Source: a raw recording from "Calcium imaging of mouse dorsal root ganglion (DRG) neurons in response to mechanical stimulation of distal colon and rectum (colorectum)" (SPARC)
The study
The authors remove the mouse colorectum with its spinal nerves and DRGs still attached, keep it in warm Krebs solution, and image whole ganglia during distension, mucosal shear and chemical stimulation of the colorectum, to characterize and locate its sensory neurons.

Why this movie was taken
It is one of many recordings across mice, ganglia and stimuli, not chosen for what it shows. It films the L2 DRG of mouse 20200403 (female, 16 weeks, zymosan group; treatment not described here). VGLUT2 sensory neurons express GCaMP6f (brighter when calcium rises). Only a small share of a ganglion's neurons serve the colon. The stimulus, read from the file name, is probably graded distension (15 to 60 mmHg); onset times are not recorded. "Lyr1" may mean a focal layer. Top: widefield fluorescence, reduced in size. Bottom: same field, aligned, each spot's rise over baseline relative to its surroundings (white 4%), lightly smoothed; it hides field-wide changes, and movement, focus shifts, debris or dust can light it up. 175 frames, about 0.2 s apart, about 35 s (timed from this mouse's other recordings); one frame in 12 kept, so brief events can be missed. Scale unknown.

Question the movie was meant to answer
Does calcium change in any neurons of this ganglion during colorectal distension, and if so, where and when?

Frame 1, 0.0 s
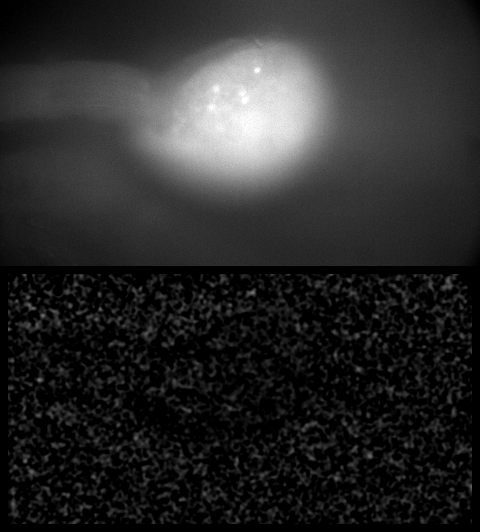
The L2 dorsal root ganglion houses the cell bodies of sensory neurons whose axons run out to peripheral tissues and into the spinal cord; here it appears as a glowing oval continuous with a dimmer nerve or root. A few of its neurons should innervate the colorectum. In such afferents, stretch of the gut wall opens mechanically gated channels at the endings, and spikes travel along the axon to the ganglion. Each spike that invades the soma opens voltage-gated calcium channels, so GCaMP6f in the VGLUT2 neurons converts firing into brightness, rising within tenths of a second and fading more slowly as calcium is cleared. Distension, probably graded, asks which somata are driven and at what point. Zymosan, an inflammatory agent in other work, might alter their sensitivity, but one ganglion cannot show that.

The ganglion now looks quiet. The change map holds only scattered grain, no stronger over the ganglion than outside it, so no neuron stands above baseline. About five somata between the nerve's entry and the far margin already shine steadily above the diffuse glow of out-of-focus neighbours. They may express more sensor, lie in better focus, or hold high resting calcium, perhaps from injury; brightness alone does not mean they are firing.

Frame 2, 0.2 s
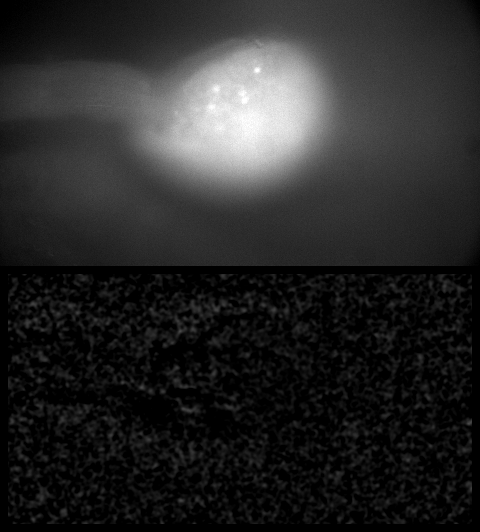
The sensory neurons remain at rest: no soma raises its calcium in these 0.2 s. The five steadily bright cells keep their brightness and show no matching spot in the change map, which fits high sensor content, good focus or raised resting calcium better than a burst of firing starting now.

The only patterned change is a few faint, thin streaks beside dark bands, in the part of the ganglion near the nerve's entry and along the nerve itself. A firing neuron should light up as a compact, rounded spot the size of a soma. The clearest streaks instead follow the rims of round shadows, probably dust, so the tissue more likely lies slightly off the position used as baseline; the somata are as sharp as before, so focus has not changed. The ganglion is still tethered to the colorectum through its nerve, so movement of the gut or bath could tug on it, but the cause is a guess and does not show that distension has begun.

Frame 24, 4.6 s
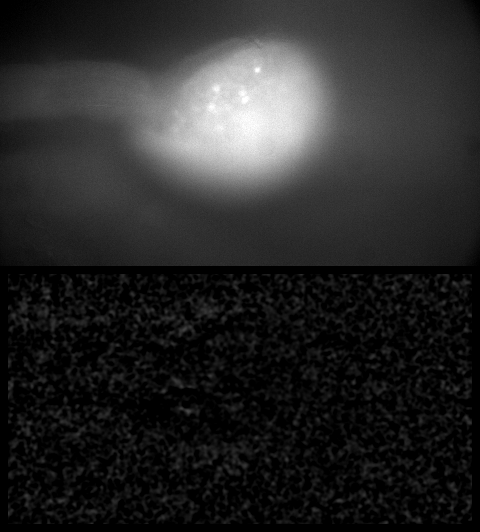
The ganglion's neurons stay quiet through these four seconds or so: no soma brightens as a compact, rounded spot in the change map, and the five steadily bright cells hold their level. Sustained firing during gut distension should build calcium in a soma into a rise lasting seconds, so no neuron resolved here seems to be driven strongly. Isolated spikes could escape, because they add little calcium and fade quickly, and cells deep in the diffuse glow could be hidden. Whether the colon has been stretched yet is unknown, so this may simply be the resting period.

The thin streaks near the nerve's entry stay in the same places for the whole interval without growing into whole cells. Meanwhile the bright somata creep together by a small fraction of a cell's width and keep their sharpness. A slow tissue shift past fixed shadows explains the streaks better than either calcium or a change of focus.

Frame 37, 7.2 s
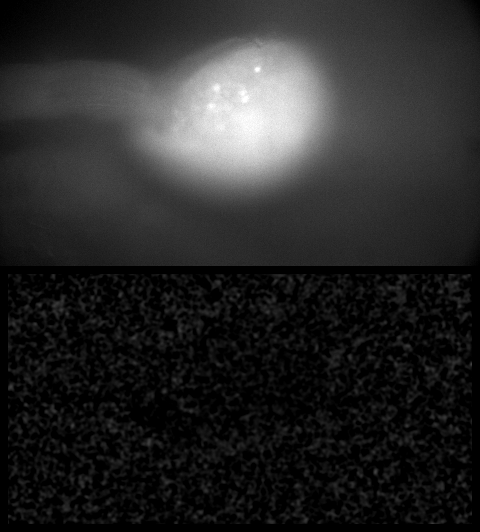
The ganglion's sensory neurons stay at rest: no soma gains a compact calcium rise, and the five bright cells keep their level. By now the ganglion has gone about seven seconds without a visible response. Either the colon has not yet been stretched, or the stretch so far drives none of the neurons resolved here; the recording cannot separate these. A silent ganglion would not be surprising, since few of its cells serve the colon and some of those may need higher pressures to fire.

At the ganglion's margin where the nerve enters, a thin streak appears beside a dark patch at about 5.4 s and is gone within a second. Its shape and its dark partner fit a sideways shift of the tissue edge better than calcium in a cell body. The earlier streaks have weakened but not quite vanished, and the bright somata have crept only about halfway back to their baseline position, so the tissue is still settling.

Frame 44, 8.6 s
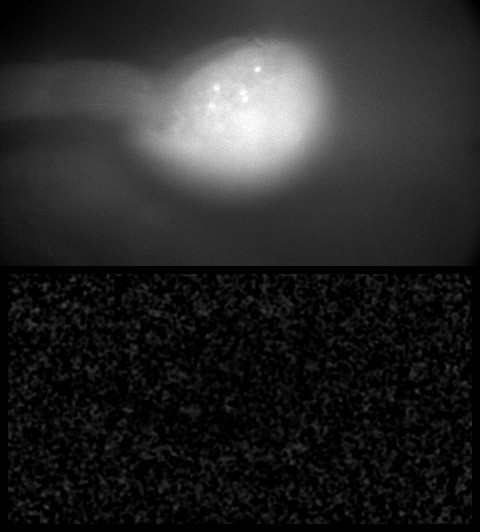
The sensory neurons stay at rest from 7.2 to 8.6 s. No soma develops a compact calcium rise, the five bright cells hold their level, and the change map contains little but grain that reshuffles from frame to frame, no stronger over the ganglion than beside it. In DRG somata GCaMP6f usually returns to baseline within 1 to 2 s [PMC6513768], so a strong burst in a resolved soma should have outlasted the gaps between these frames; single spikes could still be missed.

The streaks near the nerve's entry are now barely above the grain, and the tissue's creep toward its baseline position has slowed. That makes this stretch easier to read than the opening seconds: a soma-sized spot appearing now would be easier to credit to calcium. It does not tell us whether the colon is still unstretched or already stretched without recruiting the neurons in view.

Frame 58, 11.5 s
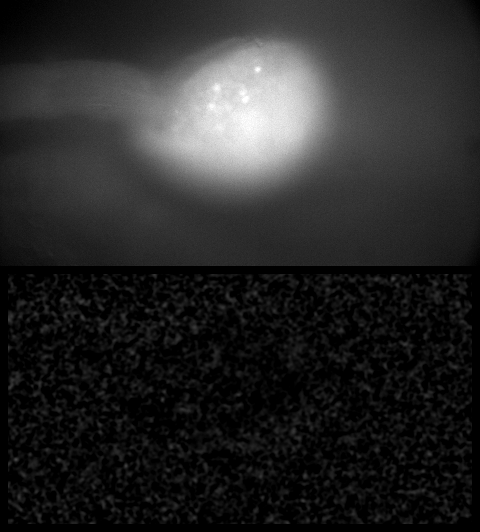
The sensory neurons remain at rest from 8.6 to 11.5 s: the five bright somata hold their level, and no other cell builds a compact calcium rise that lasts from one frame to the next. Strong, sustained firing driven by colon stretch should accumulate calcium over several of these frames, so the resolved neurons are either not being stimulated yet or are below their threshold. Weak or single-spike firing is not excluded.

Where the nerve joins the ganglion, faint streaks return at about 9.1 s, and a small smudge rises above the grain at 10.3 to 10.5 s and is gone by 11.1 s. The smudge lies on the same edge that lit up at 5.4 s, and the bright somata shift together slightly at about that time while staying sharp. A small sideways jump of the tissue is therefore likelier than a neuron's calcium transient.

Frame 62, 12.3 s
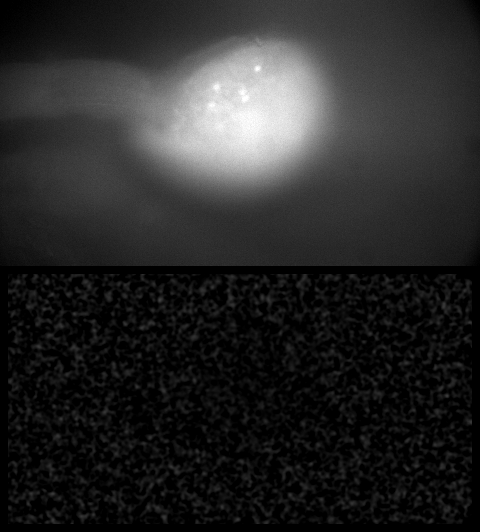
The sensory neurons stay at rest from 11.5 to 12.3 s. The five bright somata keep their level, and no cell builds a soma-sized calcium rise that persists across frames. The faint streaks where the nerve joins the ganglion fade into the grain by 12.3 s without ever filling out a cell body, so they still look like tissue movement, not firing.

As the streaks fade, the whole ganglion moves very slightly toward its baseline position, with its bright cells keeping their spacing and sharpness. The tissue is shifting sideways, with no sign that its focus changes. Gut or bath movement passed along the attached nerve could cause this, but so could the stage, so it cannot be taken as the start of distension. After some 12 s, no resolved neuron shows a detectable response, and weak or isolated spikes remain possible.

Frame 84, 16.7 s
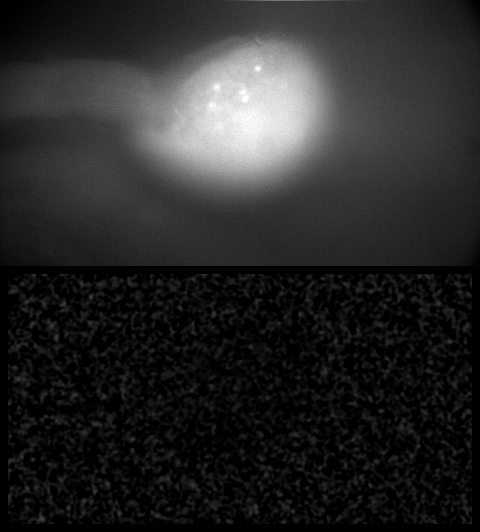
The sensory neurons stay at rest from 12.3 to 16.7 s. No soma gains a compact calcium rise that carries over from one frame to the next, and the change map shows only grain that reshuffles, no stronger over the ganglion than beside it. The five bright somata hold their level and sharpness.

Between about 15.7 and 16.3 s all five bright somata jump together by a small fraction of their width and back again, leaving no streak or spot in the map. Independent firing cells would not move in step, so this is the tissue or the field being shifted, perhaps by the gut, bath or stage. Otherwise movement is little obstacle to seeing a response here. Nearly halfway through the recording, no resolved neuron shows sustained firing. If the colon has already been stretched, the pressure has not detectably recruited these cells; if not, this is still baseline. Single spikes, or colonic neurons out of focus in the diffuse glow, could still go unseen.

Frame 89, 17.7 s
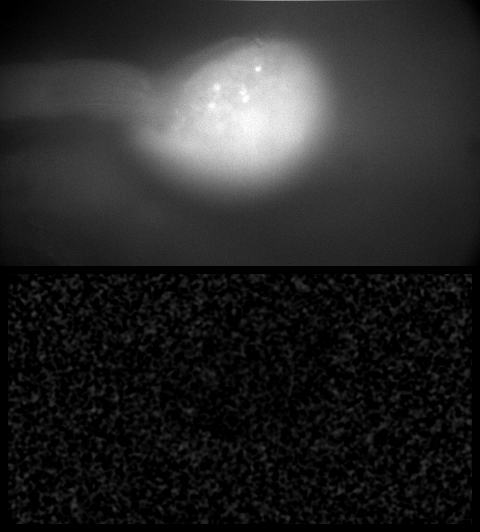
The sensory neurons still show no clear calcium response between 16.7 and 17.7 s. The five bright somata hold their level and sharpness, and no cell builds a distinct, soma-sized rise.

One faint speck inside the ganglion, near the nerve's entry, stays in about the same place from roughly 17.3 to 17.7 s, whereas the surrounding grain reshuffles. It is no brighter than the strongest grain and does not grow, so weak calcium entry in a small or deep soma is only a possibility. It lies about where the opening streaks ran, and the bright somata shift slightly together in this interval, so a small tissue shift past a fixed shadow could produce it just as well. A neuron firing repeatedly should brighten further or fill out a rounded cell body over the next second or so; a movement effect should flicker or fade. For now the speck does not show that distension has recruited a neuron.

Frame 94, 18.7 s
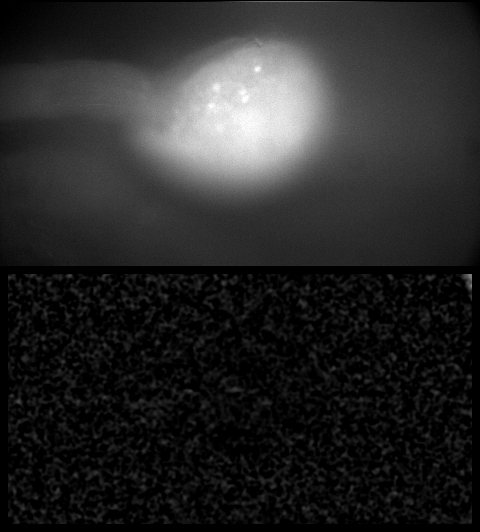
The sensory neurons still show no calcium response between 17.7 and 18.7 s. The five bright somata hold their level, and no cell fills out into a rounded rise. The faint speck near the nerve's entry sinks back into the grain instead of growing. Repeated firing in that cell should have built up or at least held calcium over this second, so noise or a small tissue shift is now the better explanation, although a single weak transient cannot be ruled out.

From about 18.5 s the whole ganglion shifts, its bright somata keeping their spacing and sharpness, and by 18.7 s a few faint, flattened streaks cross its middle, narrower than a cell body. The clearest new signal, at 18.5 to 18.7 s, lies at the far corner of the field, well outside the ganglion, so it is an edge effect of movement and not neuronal. None of this shows whether the colon is being stretched.

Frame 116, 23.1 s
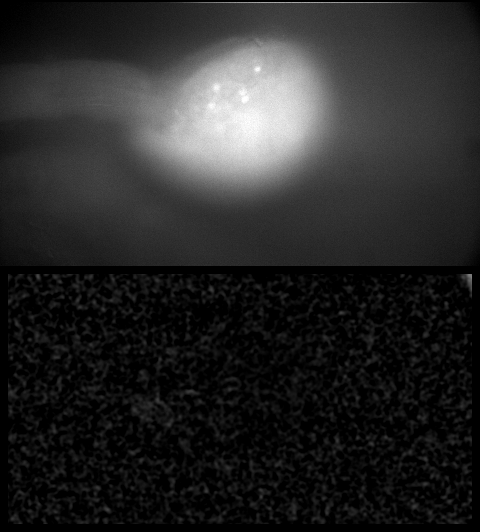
The sensory neurons still show no convincing calcium response between 18.7 and 23.1 s: the five bright somata hold their level, and no cell fills out into a lasting, rounded rise.

Two small marks in the middle of the ganglion, a flattened streak and a short arc that briefly looks ring-like at 19.5 s, keep returning in about the same places. GCaMP is often excluded from the nucleus, so a ring could mean calcium rising in a soma's cytoplasm. But the arc is usually incomplete, and neither mark strengthens over four seconds as sustained firing should make it do. Both lie on the rims of faint round shadows, and they appear at the same places in a recording of this ganglion focused on another layer, as dust on the optics would. Since the far-corner signal also persists, the tissue has probably settled into a slightly shifted position, sliding past those shadows.

By 23.1 s a faint, mottled patch forms at the ganglion's margin beside the nerve's entry, after a weaker hint at 20.1 s. Edge movement or focus could produce it, as could weak calcium entry in deep, blurred neurons; whether it builds should help decide.

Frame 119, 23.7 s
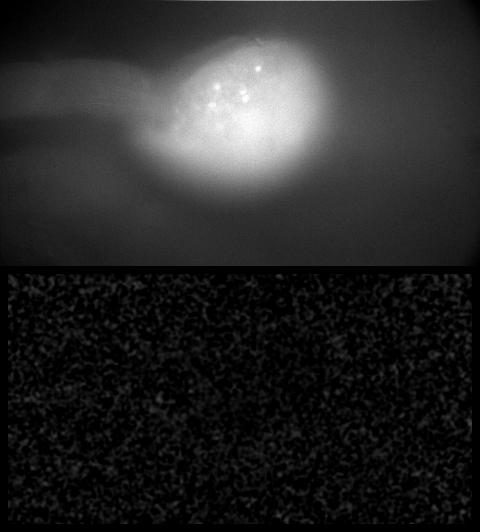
The sensory neurons still show no convincing calcium response between 23.1 and 23.7 s, and the patch at the ganglion's margin beside the nerve's entry does not build into one. It strengthens slightly at 23.3 s and gains a thin, curved streak on its inner side, next to a dark gap, then weakens; by 23.7 s only a small speck remains. The patch never resolves into rounded somata. Sustained firing should have held or added calcium, although a brief, weak transient in blurred neurons could fade about this fast.

Movement explains more: as the patch peaks, the far-corner signal outside the ganglion nearly vanishes and the marks in mid-ganglion sink into the grain, while the five bright somata shift together slightly along the nerve's direction at unchanged sharpness and brightness. The streak also lies on the edge that lit up at 5.4 and 10.5 s. The shifted position I inferred at 23.1 s was therefore temporary. What moved the tissue is unknown, so this does not mark the start of distension.

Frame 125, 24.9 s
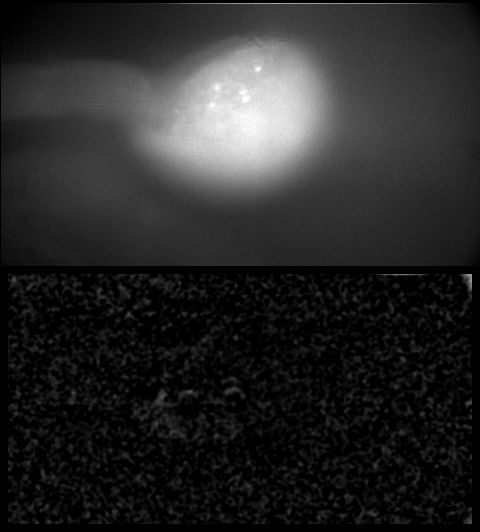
The ganglion is being moved more strongly than in the preceding seconds, and its sensory neurons still show no convincing calcium response. The patch at the margin beside the nerve's entry returns faintly from about 24.1 s and strengthens by 24.9 s, but it stays mottled and never resolves into rounded somata. By 24.7 s a faint line also traces the ganglion's edge. At 24.9 s thin arcs with dark gaps beneath appear in mid-ganglion, and the far-corner signal outside the tissue returns. At that moment the whole field is visibly shifted, while the five bright somata keep their spacing and sharpness.

Cells firing independently would not light up edges and the corner together, so sideways displacement explains most of this. The patch's slow rise before the jump leaves weak calcium entry in blurred neurons possible. A distending colon could pull on the attached nerve, but so could bath or stage movement; only a soma that stays raised once the tissue settles would point to firing.

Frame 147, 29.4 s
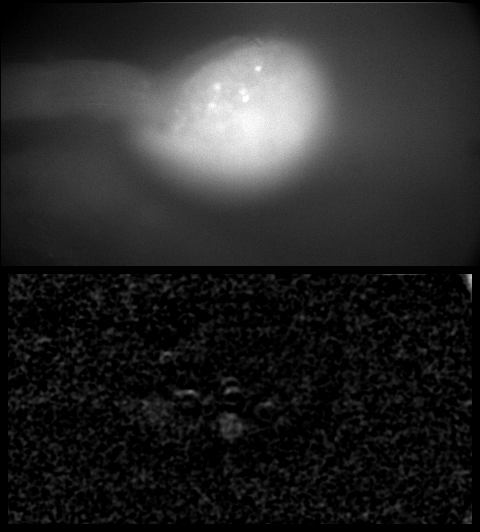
An out-of-focus sensory neuron may now be accumulating calcium, the best candidate response so far. In mid-ganglion, on the far side of the arcs from the five bright somata, a diffuse brightening comes in with the shift at 24.9 s, and from about 27 s it gathers into a rounded patch that roughly doubles in strength by 29.4 s. Repeated spikes adding calcium faster than the soma clears it could produce such a slow climb. The patch is about three times wider than the bright somata, so it would be one blurred cell or a small group. The arcs and far-corner signal hold roughly steady while the patch grows, so displacement alone explains it poorly. The first part of the rise, though, cannot be separated from the jump.

The bright somata stay sharp, so the tissue as a whole is not drifting out of focus. The margin patch also lasts but stays mottled, without clear growth. Distension could drive this neuron, but without a known onset that remains a guess.

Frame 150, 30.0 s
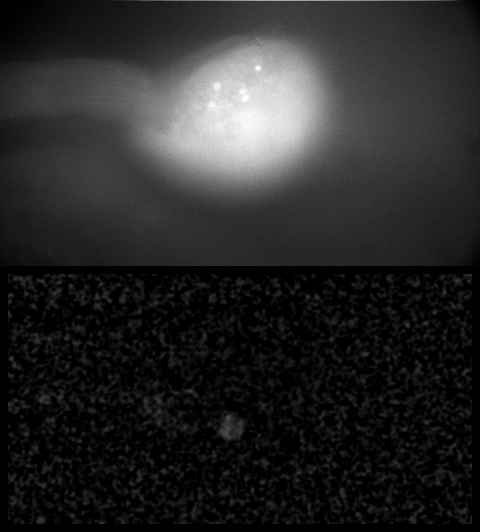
An out-of-focus sensory neuron, or a small blurred group, probably does hold raised calcium. As the tissue returns part of the way to its baseline position between 29.6 and 30.0 s, the mid-ganglion arcs and the far-corner signal all but vanish, yet the rounded patch stays in place at about the same strength. This is the test I set at 24.9 s: a displacement artifact should have faded with the others. The five bright somata stay equally sharp, so worsening blur is a poor explanation, although a focus change confined to deeper tissue remains possible.

The patch has stopped climbing over these 0.6 s, as it would if calcium entry from repeated spikes were roughly balanced by clearance. The margin patch beside the nerve's entry also survives, but it is fainter and mottled, so it is weaker evidence. The arcs disappear in step with the shift, which supports fixed dust shadows. Whether distension drives this neuron cannot be told without its onset.

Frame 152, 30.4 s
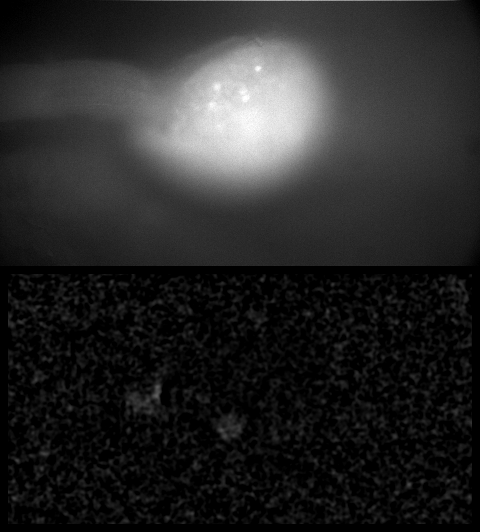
The blurred neuron, or small group, in mid-ganglion still appears to hold raised calcium. Its rounded patch stays in place while the tissue moves again, which supports calcium over a passing displacement artifact. It looks about a tenth fainter by 30.4 s. That could mean firing has slowed and pumps are beginning to clear calcium, but the difference is close to the grain.

The margin beside the nerve's entry changes most, probably because the ganglion shifts against the nerve. Its mottled patch strengthens from 30.2 s, and by 30.4 s it gains a thin bright streak beside a dark gap, on the spot that lit up at 10.5 and 23.3 s. Meanwhile the far-corner signal faintly returns, and the bright somata have slipped slightly along the nerve's direction without losing sharpness. That recurring pairing fits a moving tissue edge better than a neuron's calcium rise, though weak entry in blurred cells there remains possible. Neither change dates the distension.

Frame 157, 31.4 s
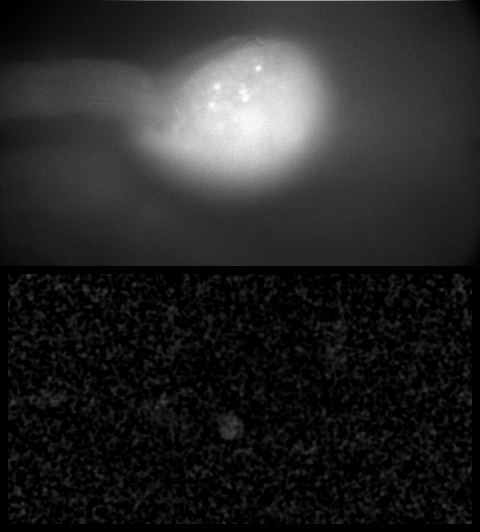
The blurred neuron in mid-ganglion still appears to hold raised calcium, and the evidence for it improves. From 30.6 s its patch tightens into a rounder, more evenly filled disc that keeps its place and roughly its strength through 31.4 s. The slight fading I noted at 30.4 s therefore did not mark the start of calcium clearance. One defocused soma should look like such a disc. A second distension recording of this ganglion, focused on another layer, supports that: at the same place a more compact spot brightens and fades. Dust on the optics should not shrink with the focal layer, so a single neuron lying outside this focal plane is now likelier than a particle or a loose group. About four seconds of raised signal would fit repeated spikes sustaining calcium entry, but the spikes themselves are not seen.

Beside the nerve's entry, the thin streak is gone by 31.0 s and the mottled patch thins to a faint haze. This again favours moving tissue there. A faint upright smudge at the opposite margin of the ganglion from about 31.2 s is probably the same kind of edge effect. The onset of distension remains unknown.

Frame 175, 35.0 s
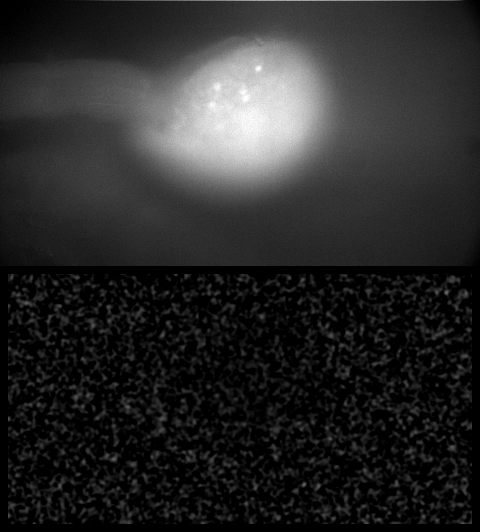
The blurred neuron in mid-ganglion probably stops firing and clears its calcium. The disc still holds its strength at 32.0 s, loses about half of it by 32.6 s and is nearly lost in the grain by 33.2 s, with at most a faint trace at 33.8 s. GCaMP6f in DRG somata usually returns to baseline within 1 to 2 s [PMC6513768], so this fall is about as fast as the sensor reports once calcium entry stops and pumps remove calcium. The five bright somata keep their position, sharpness and brightness as the disc goes, so neither a jump nor a general loss of focus explains it; a focus change confined to deeper tissue is not excluded.

The haze beside the nerve's entry spreads faintly along the nerve, where there are few somata, so movement remains likelier there. It sinks into stronger grain by 35.0 s.

The recording ends with one candidate response, raised from about 27 s at the latest to 32.6 s, and none in the bright somata. Without the stimulus timing, neither its start nor its end can be tied to distension.

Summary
Stretch-sensitive afferents carry spikes from the colon wall to their somata in the DRG. There, voltage-gated calcium channels admit calcium and GCaMP6f brightens, dimming again as pumps and buffers clear it. From 0 to about 24 s the L2 neurons showed no convincing response. The five bright somata held their level and sharpness throughout, and the passing streaks and specks fitted small tissue shifts. The tissue crept toward its baseline position over the first 12 s, jumped briefly at about 15.7 s, and shifted repeatedly from 18.5 s, most clearly from 24.9 to 29.4 s. Those shifts produced edge streaks, a far-corner signal outside the ganglion, and arcs where fixed dust shadows slid past the tissue. A rounded patch in mid-ganglion, faint at first and hard to separate from the shift at 24.9 s, emerged from about 27 s, strengthened by 29.4 s and outlasted the arcs at 30.0 s. It formed a disc, held until 32.0 s, lost half its strength by 32.6 s and was almost gone by 33.2 s. This was probably calcium rising and being cleared in one neuron outside the focal plane. By 34 s little was left of it.

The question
The movie answers partly. Calcium probably rose in one blurred neuron in mid-ganglion, from about 27 s at the latest to 32.6 s. The patch is seen at 29.4 s, and it survived at 30.0 s, when displacement signals faded. A second distension recording of the same ganglion, focused on another layer, shows a more compact spot at the same place that brightens and fades, as one cell nearer focus would. The rise here is only about one percent, below the three percent this group has used to score single transients [PMC6513768], and its first part overlaps with movement. The five bright somata showed no detectable response, and the mottled margin patch is more likely movement. "When" is answered only in movie time. The same spot also brightens late in a mucosal-shear recording, and in the other distension recording it is already raised at the first frame. It could therefore be an afferent sensitive to both stimuli or a cell that fires spontaneously; nothing ties it firmly to distension. Weak, brief or deep activity could be missed.

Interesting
1. The candidate climbed for over two seconds, held for about three, then fell within about a second. Repeated spiking that stops could do this. In earlier work by this kind of preparation each pressure step lasted 5 s [PMC6513768], so a response to one step could last about this long, but that match is a guess. Confidence that it is a neuron is moderate to high; that distension drove it, low. Repeated distensions synchronized to pressure, with this cell in focus and unstimulated periods in between, would test it.

2. Five somata stayed bright without changing. They could be healthy cells with high sensor expression, unstimulated afferents of other organs, or injured cells with high resting calcium. The steadiness is clear; its cause is not. High potassium or nerve stimulation would test whether they can respond, a ratiometric dye would measure resting calcium, and colonic retrograde tracing would show their targets.

3. The tissue moved through most of the recording, and its shifts at 18.5 and 24.9 s came just before the candidate appeared. Colon filling or contraction might pull on the attached nerve, and that pull might itself excite neurons. This is a guess: the tissue was as far off its baseline position at the very start, with no response seen, and bath or stage drift is equally plausible. If the bath held nifedipine, as in the earlier study [PMC6513768], muscle contraction would be a weaker explanation than filling. Recording colon pressure and motion together, and gently tugging the nerve alone, would separate these.

